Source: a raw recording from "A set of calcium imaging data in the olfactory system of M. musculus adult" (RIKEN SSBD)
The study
In vivo two-photon GCaMP imaging of the adult mouse olfactory system, comparing activity during nasal airflow and during odors at several dilutions. This strip is from the olfactory bulb of a living, tracheotomized mouse: mitral/tufted cells expressing GCaMP3 (brighter when calcium rises), probably their dendrites in glomeruli (inferred). Artificial sniffing, one cycle per 0.6 s (inferred).

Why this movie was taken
It is one trial of a concentration series that also has a blank, other dilutions and butyric acid. Here the odor is "Hex" (hexanoic acid or hexanal), 1:900, read from the file label. Stimulus times are not recorded; onset near 55 s is only inferred from sampled trials of the series, and the end is unknown. Both panels show the same 509 x 24 µm strip. Top: fluorescence (gray). Bottom: dF/F against the mean of 48-53 s (black no change; red +30%, yellow +80%, white +150% or more; blue -25%, cyan -50%), blurred 4 µm. 207 frames, 0.106 s apart, each the mean of 3 scans, cover 48.0-69.8 s of a 73 s recording. No motion or bleaching correction.

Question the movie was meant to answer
Does calcium along the strip change during the odor trial, and if so where, when and in which direction?

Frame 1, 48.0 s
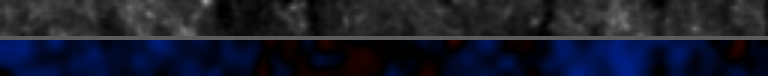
The mitral and tufted cells of the olfactory bulb, filmed here in a living mouse, carry odor information from the nose to the cortex. Each typically sends one apical dendrite into a single glomerulus, where axons of sensory neurons sharing one odorant receptor release glutamate onto it, while periglomerular and granule interneurons inhibit it. Depolarization and firing let calcium in, and GCaMP3 reports that with a lag of some tenths of a second. Sensory neurons also respond to airflow itself, so each artificial sniff can drive the bulb without odor. Against that rhythm, the trial asks whether "Hex" at 1:900 excites or suppresses particular stretches.

At 48.0 s, well before the inferred onset, the cells are near rest. The mottled, fine-textured fluorescence, in brighter patches separated by darker gaps, fits dendritic neuropil, probably of several glomeruli, though no boundary is certain. Calcium signal lies modestly below the 48-53 s mean along much of the strip's two sides, most clearly in a bright patch toward one end, while the middle sits near baseline. Probably the sniff-driven patches are caught between inhalations, with the middle less coupled to airflow; noise or slight tissue movement could also contribute, and one frame cannot show a rhythm.

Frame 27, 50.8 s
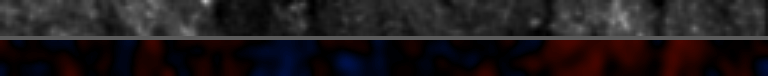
The mitral and tufted cells are still in their pre-odor state, and their calcium rises and falls once per 0.60 s, the expected sniff cycle, without building up. The bright patch swings by about 8-9% either way and the opposite side by 6-7%, with peaks near 48.2, 48.8, 49.4, 50.0 and 50.6 s. At 50.8 s the opposite side has already fallen back while the patch is still slightly raised. Such regular reversals fit airflow-driven glutamate release from sensory axons, since olfactory sensory neurons respond to air pressure itself (PMC8007577), with calcium clearance between sniffs. Structures stay in place to well under 1 µm, so tissue movement is an unlikely cause.

Most of the middle swings by only about 2%, so it is probably less coupled to airflow. A stretch at its border with the opposite side swings fully, by about 7%, and leads that side by roughly 0.08 s, while the patch trails it by about 0.05 s. Different sniff phases are expected of different glomeruli. An odor response must outlast or exceed these swings.

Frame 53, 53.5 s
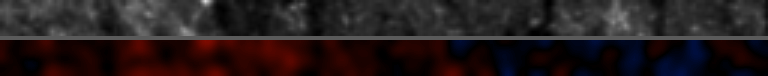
The mitral and tufted cells still show pre-odor cycling rather than a sustained response. Their calcium signal peaks once every sniff, near 51.2, 51.8, 52.3, 53.0 and 53.5 s, with troughs between, as along the whole strip near 52.1 s. The 0.6 s spacing strongly supports airflow drive, although airflow itself is not recorded. The swings stay within about 12% of baseline; the largest is one opposite-end peak at 53.0 s, so sniffs are not all equally effective.

The two sides are not quite in step. The bright patch follows the opposite side by about 0.05 s and the narrow stretch beyond it by nearly 0.1 s, which is why at 53.5 s the opposite side is already raised while the patch is only reaching baseline. Different airflow-driven input or local inhibition probably sets these phases.

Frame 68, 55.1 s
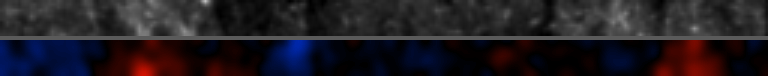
The mitral and tufted cells mostly keep cycling with airflow, but as the inferred odor onset arrives, two local calcium rises break the cycle. Around the bright patch, signal is up near 53.6 s, low at 54.0 s, slightly raised at 54.2 s, low again at 54.6 s and recovered by 54.9 s, one dip per sniff. The opposite end runs slightly ahead, already falling at 53.7 s while the patch is still raised.

At 55.0 s the opposite side enters its usual trough, and a focus beside the opposite end falls back with it to near baseline. At 55.1 s that focus rises out of phase, to about +12%, while the opposite end keeps dropping, and the narrow stretch just beyond the bright patch reaches about +11%. These could be the first odor-excited glomeruli, since both rise when the sniff rhythm should hold them low or falling, but one frame is thin evidence. The dip at the edge of the middle is as deep as that stretch's troughs in earlier sniffs, so it is probably the ordinary cycle.

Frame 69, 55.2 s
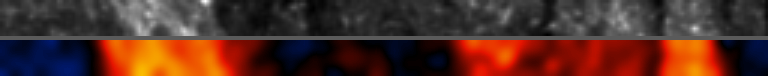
The mitral and tufted cells now fire their first large, regional response, probably to "Hex" arriving with a sniff. Within about 0.1 s, calcium signal in the domain beside the opposite end jumps to about +50%, locally above +60%, and the dendrites around its focus, near baseline a frame earlier, join in. The narrow stretch just beyond the bright patch rises about as far. The dendrites between the patch and the middle reach about +27% and the bright patch about +18%.

This exceeds every earlier swing in these notes, which stayed within about 12%, and it is selective: the opposite end stays low, while the far end and much of the middle stay near baseline. That patchiness, in domains tens of micrometres wide with some abrupt edges, fits different glomeruli receiving synchronous glutamate from receptor-matched sensory axons, and argues against a whole-strip shift. In the blank trial these cells show no comparable jump at this time. The two foci at 55.1 s now look like early odor activation, slightly ahead of their neighbours. Whether the excitation outlasts one sniff remains open.

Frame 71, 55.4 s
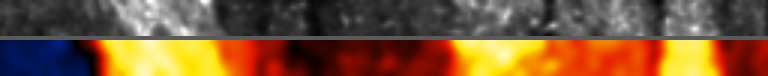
The odor-driven excitation of the mitral and tufted cells is still building, and it now separates the strip into strong, weak and unexcited domains. Calcium signal beside the opposite end climbs from about +50% to about +100%, locally above +120%, and the narrow stretch beyond the bright patch follows to nearly +100%. Both gain most in the first 0.1 s and then slow, probably as glutamate input and firing level off while GCaMP3 catches up.

The dendrites between the bright patch and the middle, already ahead of the patch at 55.2 s, pull away to almost +90%, while the patch reaches only about +40%. My earlier grouping of the two therefore hid a difference, probably separate glomeruli with different receptor affinity or latency. Their edges stay steep, against activity spreading sideways.

The middle and the end beyond the bright patch rise to about +10-15%, from weak input or out-of-focus light. The opposite end stays below baseline, perhaps through inhibition or a sniff trough. All this fits within one sniff, so persistence remains untested.

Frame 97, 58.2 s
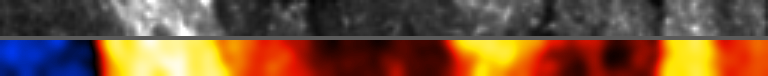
The mitral and tufted cells now hold their odor response across several sniffs, so the excitation that began near 55.1 s is sustained, with each sniff riding on it. Calcium signal beside the opposite end swings between about +95% and +125% every 0.6 s with little decline, probably because sensory axons renew glutamate release with each sniff. The narrow stretch beyond the bright patch tops out near +114% by 56.6 s, then slips to about +85%. The dendrites between the patch and the middle peak near +120% at 56.0 s and relax to about +70%. The bright patch sinks from about +45% to +12%, part of its core near baseline, probably through receptor adaptation or growing inhibition. The blank trial lowers calcium there by about 10%, so some of this suppression may not need "Hex".

The end beyond the patch climbs to about +45% within roughly a second and largely holds, as expected of weaker or delayed input. The opposite end sinks to about -15% and its sniff swing shrinks by more than half, with no such drop in the blank. Loss of sensory input is at least as likely as lateral inhibition: in other recordings, mitral/tufted suppression was nearly always matched by reduced glutamate release (PMC8059884).

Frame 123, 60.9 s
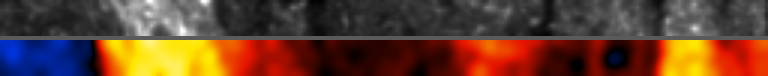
The mitral and tufted cells are still in the odor response, but excitation is now relaxing unevenly, with every sniff still visible on it. The domain beside the opposite end falls slowest: its peaks slide from about +120% to +107% and its troughs from +95% to +75-80%, so its sensory input is probably strong and renewed each sniff. The dendrites between the bright patch and the middle fall steadily from about +75% to +30%. The narrow stretch beyond the patch drops from about +85-90% to +60-65%, its dips near 60.0 and 60.5 s and recoveries near 60.3 and 60.9 s being sniff modulation over that decline.

The patch's core passes below baseline from 59.5 s in a spot about 15 µm wide, more deeply between sniffs than at their peaks. The patch is also suppressed at this time in the blank trial, so local inhibition or reduced input that does not depend on "Hex" probably contributes.

The opposite end stays near -15%, so its suppression does not track the weakening domains. Adaptation, growing inhibition or a falling odor concentration could explain the unequal decay.

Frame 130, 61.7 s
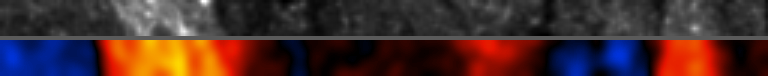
The odor excitation of the mitral and tufted cells now drops quickly in every excited domain, probably because the odor has stopped. Calcium signal beside the opposite end dips to about +67% at 61.0 s, rebounds to almost +100% by 61.3 s, then falls to about +55% at 61.7 s, below the previous trough. The narrow stretch beyond the bright patch drops from about +70% to +37%, and the end beyond it from about +30% to near baseline. In the blank trial, and in trials with another dilution or another odor, the responses also break off between about 61.0 and 61.5 s, so delivery probably lasted some 6 s, or ten sniffs. Withdrawn sensory input therefore explains this shared decline better than adaptation alone.

The patch's core instead deepens into suppression: a second spot joins the first, and both widen and nearly merge at about -20%. With structure unchanged there, slight movement looks less likely than inhibition, reduced input or afterhyperpolarization following the excitation.

The suppressed opposite end briefly shallows to about -5% near 61.3 s, in step with the rebound, so it keeps some sniff-driven input.

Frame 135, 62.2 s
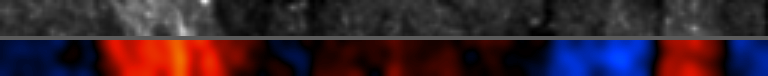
The mitral and tufted cells are losing odor excitation, while suppression lifts at one end of the strip and grows at the other. At the opposite end, calcium signal climbs from about -14% at 61.7 s to baseline by 62.0 s, then slips partly back by 62.2 s. This peak comes one sniff after the shallow one near 61.3 s and reaches higher, so airflow-driven input is probably breaking through again. The strongly excited neighbour pauses near +55% at 61.9 s, then falls to about +30%. Relief of lateral inhibition, or recovery of sensory input as the odor clears, could both release the opposite end.

The bright patch's core shows almost no such rebound; its two spots merge at about -20 to -25%. The end beyond it, once excited, sinks to about -11%, while the narrow stretch between them stays weakly excited, falling to about +20%. Because suppression follows excitation in both, delayed inhibition or afterhyperpolarization is likely, but reduced sensory input could contribute. In the blank trial the patch instead rebounds above baseline at this time, so its undershoot here probably depends on the odor response.

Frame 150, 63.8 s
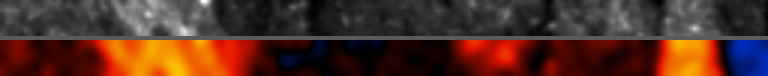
The mitral and tufted cells reach the bottom of their decline and then reverse it: excitation regrows in three domains, and suppression lifts from the bright patch. In the narrow stretch beyond the patch, calcium signal climbs from about +16% at 62.4 s to roughly +55%, with peaks at 62.6, 63.2 and 63.8 s, one per sniff. The domain beside the opposite end, down to troughs of about +15-20% near 62.9 and 63.5 s, regains about +54%. The dendrites between patch and middle rise from baseline to about +20%.

The patch's core recovers from about -22% to slightly above baseline on the same pulses, with shallower troughs each time, as expected if local inhibition or afterhyperpolarization wears off. The opposite end again swings with each sniff, between about -5 and +11%. The end beyond the patch stays near -17%, so suppression there is separately controlled.

The blank trial shows no such regrowth, so it probably depends on the odor just delivered. Odor lingering in the nose or tubing, disinhibition and an off-response remain possible. Mouse mitral/tufted off-responses do outlast odor, but were anticorrelated with the on-response (PMC13066794), whereas here the regrowing domains are ones the odor excited.

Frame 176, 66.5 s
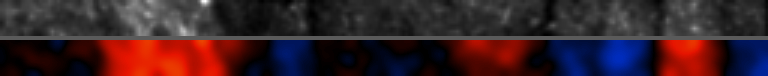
The mitral and tufted cells hold their renewed excitation through several more sniffs, each giving one clear pulse. Calcium signal beside the opposite end peaks at about +55-60% near 64.3, 64.9, 65.6 and 66.1 s and falls to about +25-30% between. The narrow stretch swings between about +27 and +55%, and the dendrites between patch and middle between about +10 and +30%. These swings are some two to four times larger than before the odor, so each inhalation now drives these cells harder, through lingering odor or a raised response to airflow.

The bright patch's core dips to about -10% and rises to about +7%, close to its pre-odor cycle, so its dips are mostly ordinary sniff troughs; only by 66.5 s, at about -13%, is one slightly deeper. The opposite end also cycles as before odor, a few percent higher. The end beyond recovers from about -14 to -7%. The stretch flanking the strongest domain, excited by up to +40% during the response, now swings between baseline and -12%, a slightly lowered sniff cycle that slow inhibition or reduced input could explain. Lasting excitation fits a brief off-response poorly.

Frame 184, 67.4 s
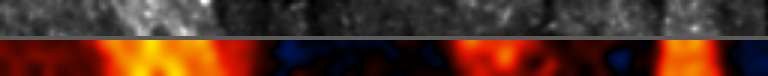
The mitral and tufted cells repeat their sniff-locked excitation with little further decline, and two more cycles follow cleanly. Calcium signal beside the opposite end rises from about +30% at 66.5 s to +62% at 66.7 s, returns to +28% at 67.0 s and regains +58% by 67.4 s, one sniff apart.

The order is also clear: this domain and the opposite end are already well up at 66.6 and 67.3 s, whereas the bright patch and the narrow stretch gain most about one frame, 0.1 s, later. The patch side therefore lags as it did before the odor, probably through a different sniff phase of its sensory input or local inhibition.

The patch's core nears baseline at 66.8 s, sinks to about -13% by 67.2 s, little deeper than its pre-odor troughs, and keeps a small suppressed spot at 67.4 s. The dip flanking the strongest domain deepens at that neighbour's trough and nearly vanishes at its peak. Fast lateral inhibition explains this poorly; the stretch probably follows its own airflow cycle around a slightly lowered level.

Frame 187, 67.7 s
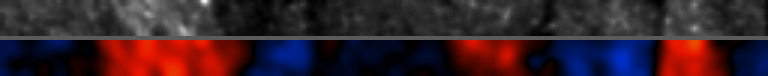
The mitral and tufted cells enter another trough between inhalations, and the two sides of the strip let go in sequence. Calcium signal in the domain beside the opposite end starts falling by 67.5 s and slides from about +58% to +25% by 67.7 s, and the opposite end drops with it to just below baseline. The narrow stretch still holds close to its peak, about +47%, at 67.5 s and then falls to roughly +26%, which supports the lag of the patch side by about 0.1 s. Glutamate input probably lapses after each inhalation while calcium is cleared and GCaMP3 relaxes.

The bright patch's core stays near baseline until 67.5 s, then sinks to about -12%, its remaining spot deepening and spreading. That depth matches the troughs airflow alone produced before the odor, so no extra inhibition is needed to explain most of it. The dip flanking the strongest domain deepens as that neighbour falls, again unlike fast lateral inhibition. Shallow dips such as the opposite end's resemble ordinary pre-odor troughs.

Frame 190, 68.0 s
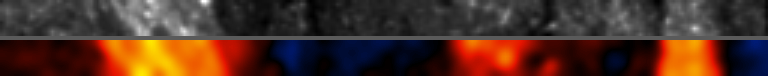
The next inhalation drives the mitral and tufted cells up again, for a third clean cycle about 0.6 s after the 67.4 s peak. In the domain beside the opposite end, calcium signal already rises at 67.8 s and levels off near +58% at 67.9-68.0 s. The opposite end rises with it to slightly above baseline and is already slipping back by 68.0 s.

The narrow stretch stays near +25% until 67.8 s, then jumps to about +53%, and the dendrites between patch and middle follow the same delay. This again supports a patch-side lag of about 0.1 s, probably from later sensory input.

The patch's core recovers from about -12% to around baseline, leaving one faint suppressed spot, a rise and fall close in size to its pre-odor cycle, so each sniff still delivers it airflow-like input. The end beyond stays near -5%, barely following. The dip flanking the strongest domain shallows as that neighbour rises, matching its earlier behavior. Peaks are nearly holding, so excitation shows no clear decline.

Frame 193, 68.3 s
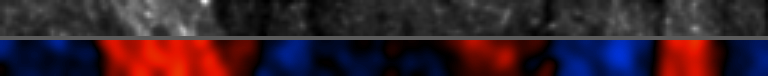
The mitral and tufted cells lapse into the next trough between inhalations, again letting go on the opposite-end side first. Calcium signal in the strongest domain falls from about +58% to +30% by 68.2 s, then levels near +27%, while the opposite end slips below baseline by 68.2 s. The narrow stretch still holds +47% at 68.1 s before falling to about +25%, a third sign of the roughly 0.1 s patch-side lag. Troughs resemble those at 67.0 and 67.7 s, so calcium clearance and GCaMP3 decay probably leave the same residue each cycle.

The low calcium in the bright patch spreads from one faint spot across nearly its whole width, reaching about -14% in the core and -20% in places. Because the baseline averages whole sniff cycles, a trough falls below it without any inhibition; this one is only slightly deeper than pre-odor troughs, which reached about -12%. At most a mild added suppression is therefore needed. The flanking dip deepens by 68.2 s, then eases slightly while its neighbour stays low, as expected of a stretch whose airflow cycle runs slightly ahead.

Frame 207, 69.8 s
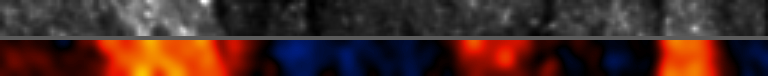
The mitral and tufted cells end the record still cycling with each sniff, excited in some domains and mildly suppressed in others. Calcium signal in the strongest domain peaks near 68.5, 69.2 and 69.7 s at about +50-55% and falls to about +20-25% between, down from about +60% and +28% near 66.7 s, so excitation is fading slowly, some 15 s after onset. The blank trial has no late excitation, so it probably depends on the odor given earlier. Since all trials change near 61 s, when delivery probably ended, lingering odor or a raised response to airflow fits better than continued delivery.

The patch side lags again: at 69.1 s the strongest domain has largely recovered while the bright patch's core is only partway up, and at 69.6 s the opposite end is already slightly raised while the core sits at its trough. The core falls to about -16% at troughs and just reaches baseline at peaks, a pre-odor-sized swing around a level about 8% lower. The flanking dip runs from about -4 to -14% in the same way. Such lowered levels favor slow inhibition or weaker input over suppression confined to troughs.

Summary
Mitral and tufted cells receive glutamate from sensory axons in their glomeruli, while interneurons inhibit them; GCaMP3 reports the resulting calcium. Before 55.1 s their calcium cycled around baseline every 0.60 s, mostly by less than 10%, as expected of airflow drive. Between 55.1 and 55.4 s several sharply bounded domains rose together, the strongest, beside the opposite end from the bright patch, soon swinging between about +95 and +125% with each sniff. The narrow stretch beyond the patch reached about +114%, the dendrites between patch and middle about +120%, while the middle gained only about 10% and the opposite end sank to about -15%. The patch rose to about +45%, then faded. Excitation waned, then fell quickly from about 61 s, when the blank and the other odor trials also change, so delivery probably lasted about 6 s. The patch's core undershot to about -20% near 62.3 s. By 63.8 s excitation had partly regrown, and it pulsed with each sniff to the end, fading slowly. The opposite end and the patch returned to roughly their airflow cycle, the patch ending slightly lower. Separate glomeruli with different receptor input and inhibition probably explain this patchwork.

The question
Calcium changes clearly along the strip, in both directions. The 55.2 s frame shows excitation beside the opposite end, in and around the bright patch and in the narrow stretch beyond it, far above the pre-odor cycle. From about 55.5 to 61.5 s the opposite end is suppressed, and from about 61.5 to 63 s the patch core is. Frames at 67.4 and 69.8 s show weaker, sniff-locked excitation lasting to the end. The blank trial shows only about +20% in the strongest domain and about -12% in the patch over the same 6 s, and no late excitation, so most of the response depends on the odor. It also means that the valve, solvent or air contributes a little. The 1:8100 trial repeats the early pattern and the late excitation of the strongest domain, but butyric acid gives a different map. Exact stimulus times remain unrecorded.

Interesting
1. The bright patch responds less to the stronger odor: about +40% here and fading to below baseline, against about +80% at 1:8100, where it stays excited after the odor. Such responses that shrink with concentration are known in mitral/tufted glomeruli and fit recruited inhibition (PMC11908152). The difference is clear in these two trials, the mechanism is not, and trial order could matter. Shuffled repeats, with GABA receptors blocked locally, would test it.

2. After about 62.5 s, well past the probable odor end, sniff pulses in three domains are two to four times larger than before the odor. This could mean lingering odor, a raised response to airflow, or disinhibition. The change is clear, its cause unknown. A photoionization detector in the nasal line, varied odor duration and imaging of sensory axon terminals would separate these.

3. The patch side trails the strongest domain by about 0.05-0.1 s, but already did so before the odor and in the blank, so this lag belongs to airflow, not to "Hex". During the odor the phases shift instead: measured against the opposite end's steady cycle, the strongest domain moves about 0.1 s earlier and the patch slightly later, and both largely return afterwards. This would suit a code in which odor sets each glomerulus's phase. Confidence is moderate, since shifts are about one frame. Faster scans aligned to recorded airflow would test it.

